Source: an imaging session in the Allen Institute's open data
# A motor cortex neuron learns to answer a cue, falls silent for a minute, and returns

Twelve minutes into its task, a mouse that had just earned thirty-nine rewards in a row stopped earning any. The reward depended on one neuron in its motor cortex, and for about a minute that neuron produced no bursts. The cells around it stayed just as active as before, but their pattern slid back to what it had been in the first minutes of the task. Then the neuron returned. The skill had taken 33 trials to establish, and it was back at full speed within three.

The lapse suggests that part of what looks like learning here is a state that the circuit can enter and leave, shaped partly by whether the mouse has just drunk. Movement was involved too: when the neuron performed well, the brain shifted by a few micrometres as the water arrived.

## The circuit and the task

The cells are excitatory neurons 125 µm deep in primary motor cortex, near the top of layer 2/3, in an eight-month-old female mouse. Neurons in this layer combine input from other cortical areas and the thalamus, excite one another, and drive the deeper cells that carry motor commands. Here they made the calcium indicator GCaMP6s. Activity is given as the fractional rise in fluorescence over baseline (ΔF/F), so 1.0 means a doubling. Twenty-nine cells chosen by the experimenter were followed through four minutes of rest and fifteen minutes of task.

One of them, the conditioned neuron, controlled a motorised water spout. Each trial began with the spout withdrawing and a sound, together called the cue here. Whenever the neuron's fluorescence rose more than about 0.5 above baseline, the spout stepped towards the mouth, faster for stronger activity. If it covered 6 mm within ten seconds, the mouse could drink. The next trial was withheld until the neuron had been quiet for half a second. The rules never changed, and the mouse succeeded on 71 of 85 trials. Its earlier experience with the task is unknown.

The task also scheduled one to three seconds of blue light between trials, longer when recent trials had been slow. A step of about 0.03 in the cells' signal, exactly when the light was due to end, suggests that it was on. Its target and effect are unknown.

Other work shows that mice learn this task within minutes, and that the conditioned neuron changes more than most of its neighbours. Connections also change, especially among cells active just before the trial starts (Daie and colleagues, 2026, bioRxiv preprint). All measurements below come from this one session. The mechanisms offered for them are interpretations.

## 1. The conditioned neuron's bursts became frequent, large and well timed

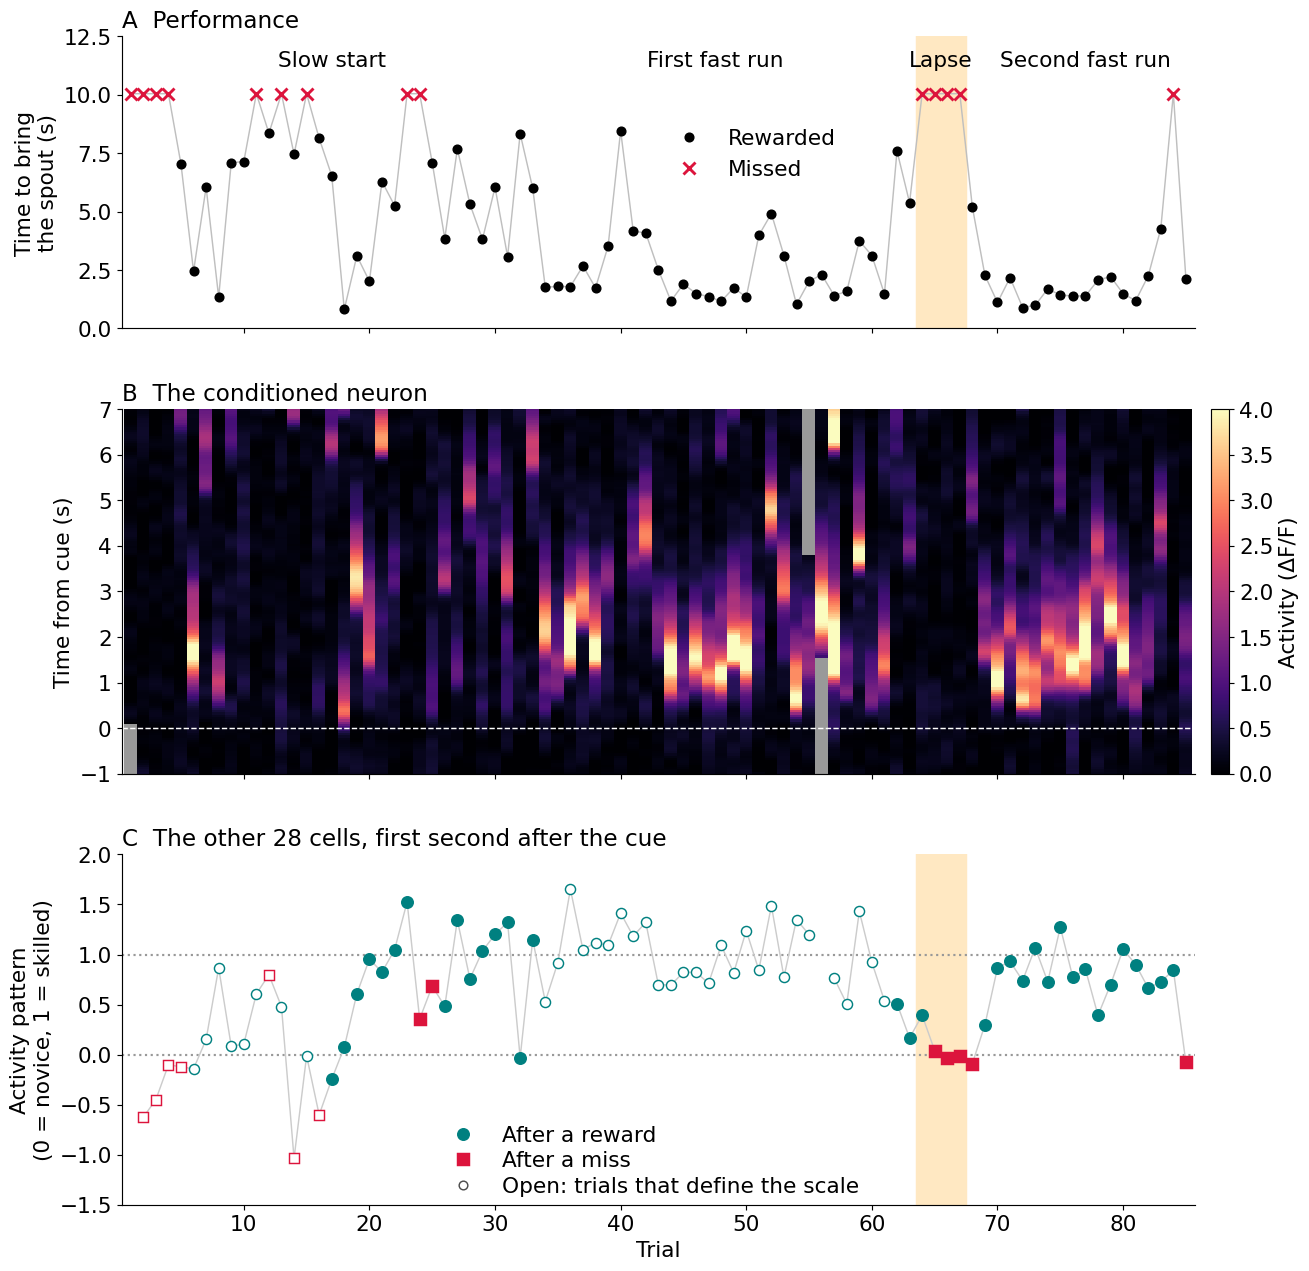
Performance fell into four phases, chosen by eye (panel A). In a slow start of 33 trials, the mouse missed nine and the median trial took 7.1 seconds. In a first fast run, trials 34 to 61, it missed none and the median was 1.8 seconds. Two slow successes then led into the lapse, four misses in a row. In a second fast run, trials 69 to 82, the median was 1.5 seconds. The first improvement looks sudden, but a steady ramp describes it nearly as well as a step.

The neuron worked in bursts, rises above 1.0 that lasted about a second at half height (panel B; grey marks missing signal). It made 1.8 bursts a minute at rest, 3.3 in the slow start, and 6.9 and 7.8 in the fast runs. Their median height grew from 2.0 in the slow start to 3.5 and 3.0. Only 5 of 24 early bursts peaked within three seconds of a cue, compared with 34 of 47 later ones. Between trials the neuron stayed about equally quiet in every phase, even before the task required it.

Both the amount and the timing mattered. Its resting activity, had it driven the spout, would have won about 27% of trials. Its activity in the first fast run, with trials started at random moments, would have needed a median of 3.9 seconds, twice the real time.

No other cell gained as much, although phases defined by this neuron's success favour it. In the two seconds after the cue, its mean activity rose from 0.38 in the slow start to 1.28 in the fast runs. Only four of the 28 neighbours changed clearly, two upwards and two downwards. None gained more than about 0.3, but one lost nearly 0.9.

A cell that had simply become more excitable should also have been more active while waiting. This one more probably came to receive a stronger input at a particular moment in the trial.

## 2. During the lapse, the neighbours returned to their novice pattern

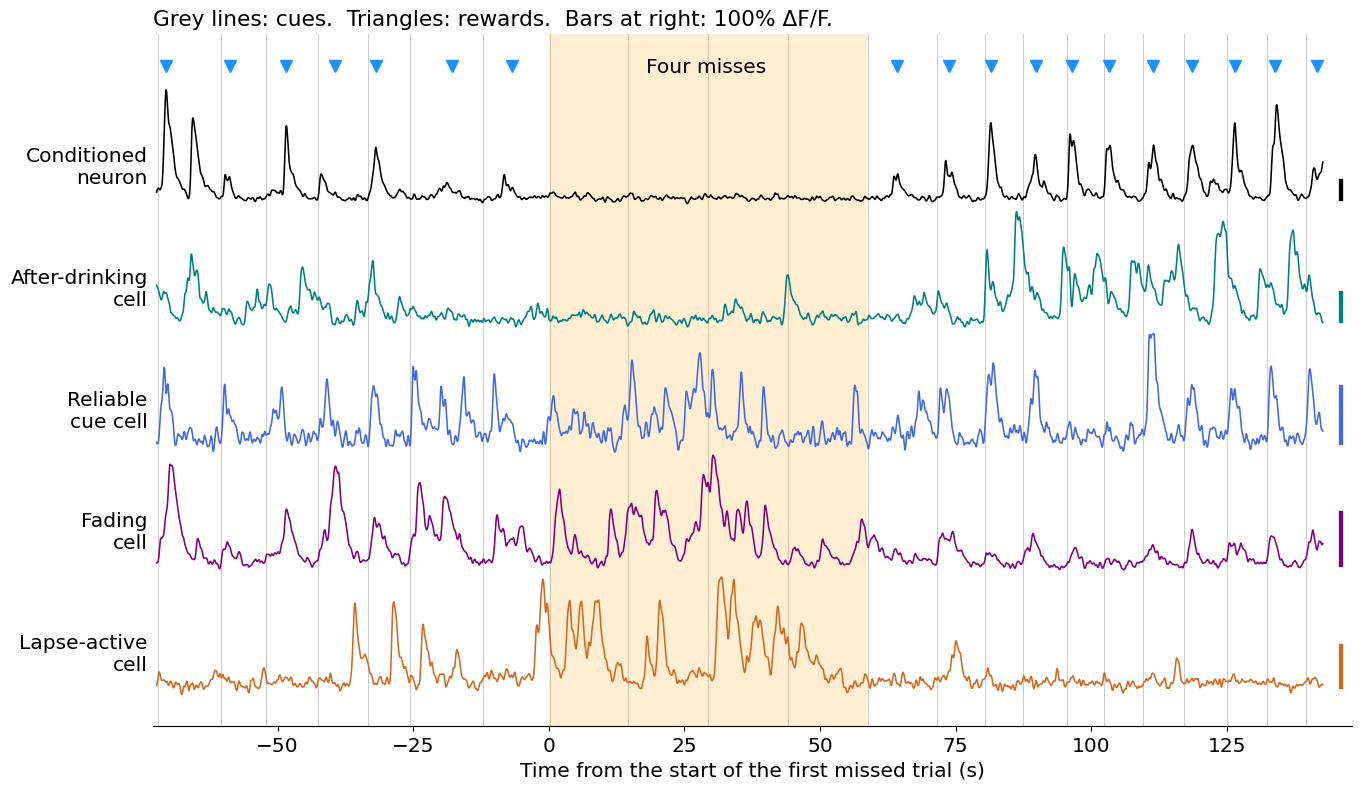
For the 59 seconds of the lapse, the conditioned neuron's smoothed signal never exceeded about 0.4. Its neighbours did not share the silence. Their mean activity was 0.43, against 0.44 in the first fast run. What changed was which of them were active.

One neighbour, the fading cell in the figure, had been prominent at the start. Its activity in the first second after the cue fell from 0.72 in the earliest trials to 0.30 in the first fast run. Alone, that would look like adaptation. But it returned to 0.80 in the lapse and fell again to 0.27 afterwards. Another, the lapse-active cell, averaged 0.45, 0.20, 0.79 and 0.19 across whole trials in the same four periods.

The group's pattern in the first second after the cue can be placed on a scale where 0 is the novice pattern of trials 2 to 16 and 1 is the skilled pattern of the first fast run (first figure, panel C). Other trials played no part in setting that scale. The lapse scored 0.10, and the second fast run scored 0.80. The same reversal was present before the cue, with scores of 0.16 and 0.76, and it did not depend on any single cell. Cell by cell, the changes on recovery resembled those of the original learning, though only moderately (correlation 0.43).

Bleaching or slow drift would not reverse twice, and every cell's baseline brightness held to within 10% across the session. Lack of water is a more serious rival, since both early trials and lapse trials often followed misses. Among trials that did not set the scale, the 34 that followed a reward averaged 0.76, with no relation to speed. The seven that followed a miss, four of them in or just after the lapse, averaged 0.12. Yet water was not the whole explanation. Early trials scored only 0.27 even after a reward, and trials 62 to 64, each following a reward, had already slipped to 0.36.

Recovery was quick. The three trials after the lapse took 5.2, 2.3 and 1.1 seconds. It seems unlikely that synapses lost the skill and rebuilt it so fast. More probably the learning survived, while a change in engagement or strategy stopped the circuit from using it. Mice in other tasks switch between good, poor and disengaged states lasting minutes, in step with arousal and movement (Hulsey and colleagues, 2024, Cell Reports). This session contains only one such episode, identified after the fact.

The skilled pattern was neither enough for speed nor needed for it. In trials 17 to 33 the neighbours already scored 0.77, while the median trial still took 6.0 seconds. An isolated miss near the end scored 0.85, and the 2.1-second success that followed scored −0.08. The pattern may mark a settled rhythm of drinking and waiting, with something else recruiting the conditioned neuron.

## 3. The cue kept reaching the circuit when the conditioned neuron failed

Eighteen of the 29 cells became more active in the second after the cue, and two became less active, by more than randomly placed cues would produce. Nine rose by more than 0.3. The smaller responses may include light from surrounding axons and dendrites. The reliable cue cell in the figure above rose on 93% of trials.

Several of these cells led the conditioned neuron. On successful trials from the first fast run onwards, four cue-responsive neighbours reached half of their average response 0.3 to 0.6 seconds after the cue. The conditioned neuron needed 0.9 seconds, and its timing varied from trial to trial.

Their response was largely indifferent to performance. Averaged over the 17 cue-responsive neighbours, it was 0.25 in the earliest trials, 0.37 in the first fast run, 0.33 in the lapse and 0.26 in the second fast run. The conditioned neuron's response in the same window was 0.24, 0.60, 0.10 and 0.94. The neighbours responded unevenly across the four lapse trials, and weakly on the last, but as a group they neither habituated over the session nor shut down.

The circuit had therefore not simply stopped registering the start of a trial. What came and went was the step from a widely shared start signal to a burst in one cell. The start signal could reflect the sound, the withdrawing spout or an orienting movement.

## 4. Skilled bursts came with a movement as the spout arrived

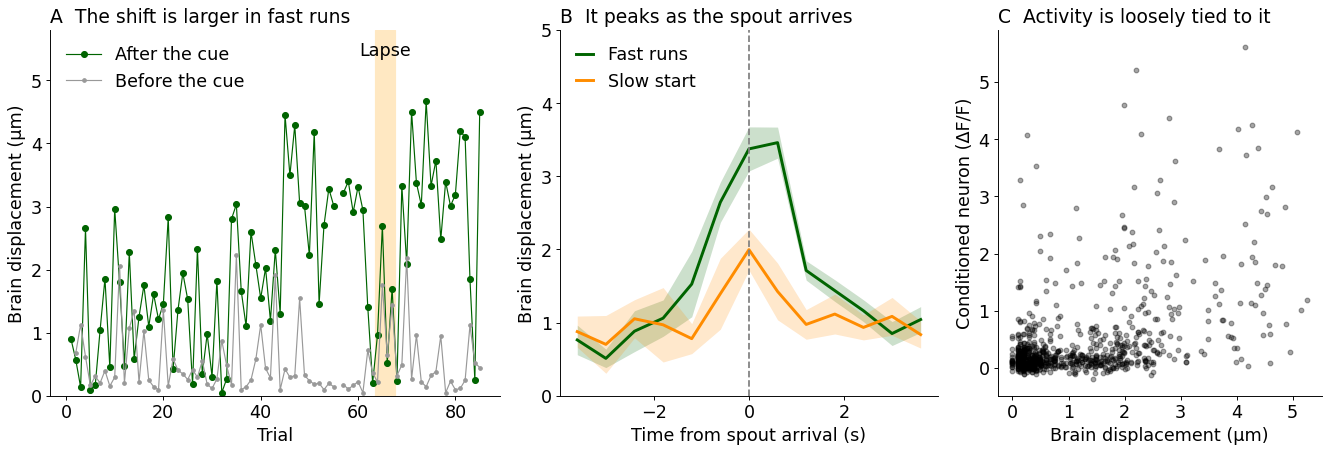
The brain of a head-fixed mouse shifts slightly when the animal moves, so its displacement is a crude record of behaviour. In the period from half a second to about three seconds after the cue, it averaged 1.1 µm in the slow start. It rose to 2.7 µm in the first fast run, fell to 1.3 µm in the lapse, and reached 3.4 µm in the second fast run (panel A). Just before the cue in the fast runs it was only 0.4 µm.

The shift peaked when the spout arrived (panel B), so slow trials partly just postponed it. But it also grew, from about 2 µm at arrival in the slow start to 3.5 µm in the fast runs. Steady drinking did not explain it, since it began before the tongue touched the spout and faded while licking continued. Reaching could, as the tongue typically made contact within 0.1 seconds of arrival.

Of the conditioned neuron's 71 bursts, 57 (80%) came within 1.2 seconds of a displacement above 2 µm, against 34% of random moments. Most bursts also delivered the spout, however, and only about 40% of the others came with such a shift.

Movement could fake a burst by carrying brighter tissue into the measured region, but it is unlikely to be the main source here (panel C). Ten bursts, one as large as 4.5, occurred with about 1 µm of displacement or less. During 40% of large displacements the neuron stayed below 0.5. Within the fast runs, larger shifts did not reliably bring larger responses (rank correlation 0.17). Some contamination remains possible, because position was sampled only about once a second.

One guess is that the mouse found a brace, push or limb movement that tends to recruit this neuron, and learned to make it on cue. Equally, it may have reached more vigorously for the approaching spout. In either case, the mouse was not still during its fast successes.

## 5. Most cells went quiet during drinking, and others woke as it ended

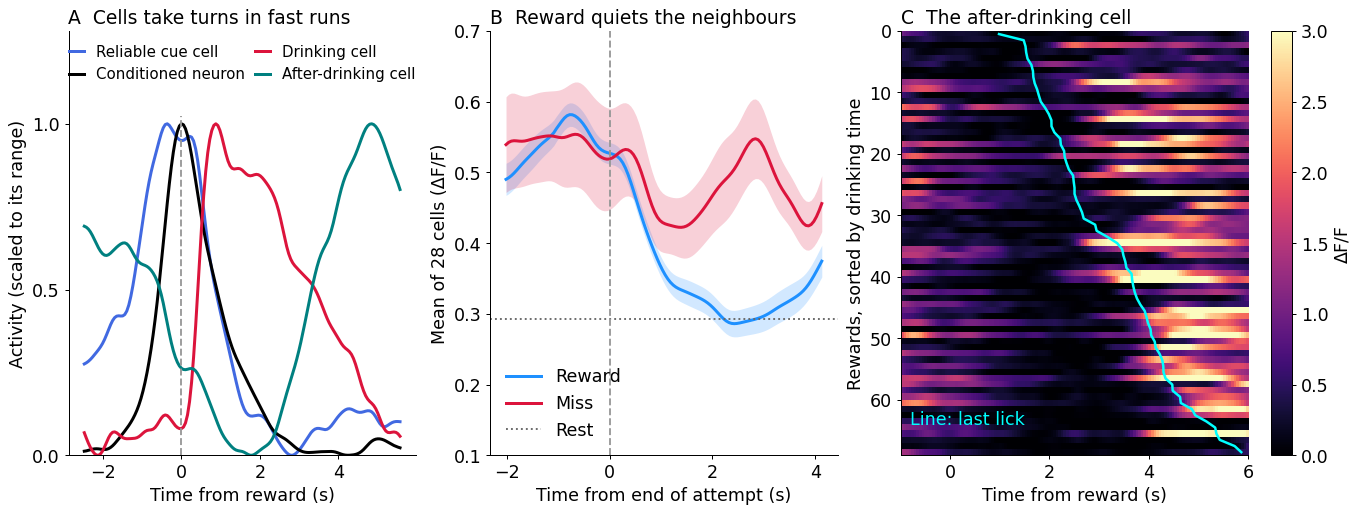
Different cells occupied different parts of the trial (panel A). Cue cells rose first, and the conditioned neuron peaked as the spout arrived, as the task requires. The mouse then licked at about 7.5 times a second for a median of 3.2 seconds.

During drinking, most of the circuit went quiet. Between 1.5 and 3 seconds after reward, 21 of 29 cells were less active than just before it, and only three were more active. The neighbours' mean fell from 0.56 to 0.30, almost exactly its resting level of 0.29 (panel B). Most of the fall preceded the blue light. After a miss the mean dipped briefly, but in the same window had fallen only from 0.54 to 0.49. No sound or spout withdrawal announced a miss, so the mouse may have kept trying.

One clear exception, the drinking cell, rose by 0.60 on average within about a second and a half of reward. It rose after 83% of rewards and showed no average rise after misses. Water and licking came together, so it could signal either.

Another cell came on as drinking wound down (panel C). It switched on after 54 of 69 rewards, a median of 0.1 seconds after the last lick, give or take a second. The locking was loose: each extra second of licking delayed it by about half a second, and it often began before licking had stopped. The light period after misses did not rouse it. A second cell followed about 1.6 seconds after the last lick. Both were typically still active when the next cue came.

Most of these cells thus seem tied to the effort of getting the spout, and few to consuming the water. Their silence could reflect withdrawn excitation or active inhibition, which calcium signals cannot separate. The after-drinking cells may accompany a return to a ready posture. Daie and colleagues also describe activity linked to the end of consumption.

## 6. Activity before the cue only hinted at the next trial

The after-drinking cell tracked the mouse's fortunes. Its activity in the two seconds before the cue was 0.48 in the earliest trials and 1.29 in each fast run. It fell to 0.24 before trials 62 to 64, although a reward had preceded each. Across the session, higher values went with faster trials (rank correlation 0.47).

Much of that link reflected the slow phases of the session. Allowing for trial number, the previous trial's result and the length of the wait reduced it to 0.26, no more than the best of 29 cells could reach by chance. The cell was not required for speed either: one 1.1-second success followed a wait in which it was silent.

Another hint ran the other way. When one of the cue-responsive cells was already active before the cue, the trial was slower (−0.47, or −0.36 after the same allowances). That is on the edge of chance, and the best-predicting cell changed with the moment examined. Brain movement before the cue also went with slower trials (−0.34, but only −0.15 after the allowances). The neighbours' overall activity had no clear predictive value (−0.16).

This faintly echoes the published finding that activity before a trial predicts performance. Quiet cue cells may have been favourable here, whether through cortical preparation or simply the absence of fidgeting.

## 7. The conditioned neuron had no tight partner

The cells mostly acted independently. The median correlation between two cells was 0.05, and the strongest shared fluctuation held only 12% of the variance. A global arousal signal or shared background light therefore did not dominate them.

Against that background, five pairs stood out, with correlations of 0.37 to 0.52 beyond their average responses to cue and reward. Their frame-to-frame noise was unrelated, so they were not single cells counted twice. Across all pairs, coupling during the task resembled coupling at rest (correlation 0.39, where shuffled cell identities almost never exceeded 0.19). Part of the circuit's organisation probably preceded the task, although light shared between nearby cells could contribute.

The conditioned neuron belonged to none of the five pairs. Its closest companion correlated with it at 0.46, but only at 0.21 beyond their shared trial timing, similar to their 0.27 at rest. Its correlation with the reliable cue cell rose from 0.16 in the slow start to 0.40 afterwards, which might suggest a strengthening connection. Beyond shared trial timing, however, their correlation over the session was just 0.09. The two cells mostly came to fire at the same stage of the trial. The inputs that drove the learned burst probably lay outside this small sample.

## What the session suggests

Three things could be told apart in this patch of cortex. A start signal was present from the beginning and survived failure. A broader pattern of activity appeared after about twenty trials, vanished in the lapse and came back, following recent water more closely than speed. A timed burst in one neuron, usually accompanied by movement, became dependable last and earned the water.

These observations do not locate the plasticity, and they are compatible with the local rewiring reported elsewhere. They do show that a difference between early and late activity need not be permanent. In this mouse, the neighbours' early-to-late change undid itself within a few trials and was restored just as quickly, with the skill intact.

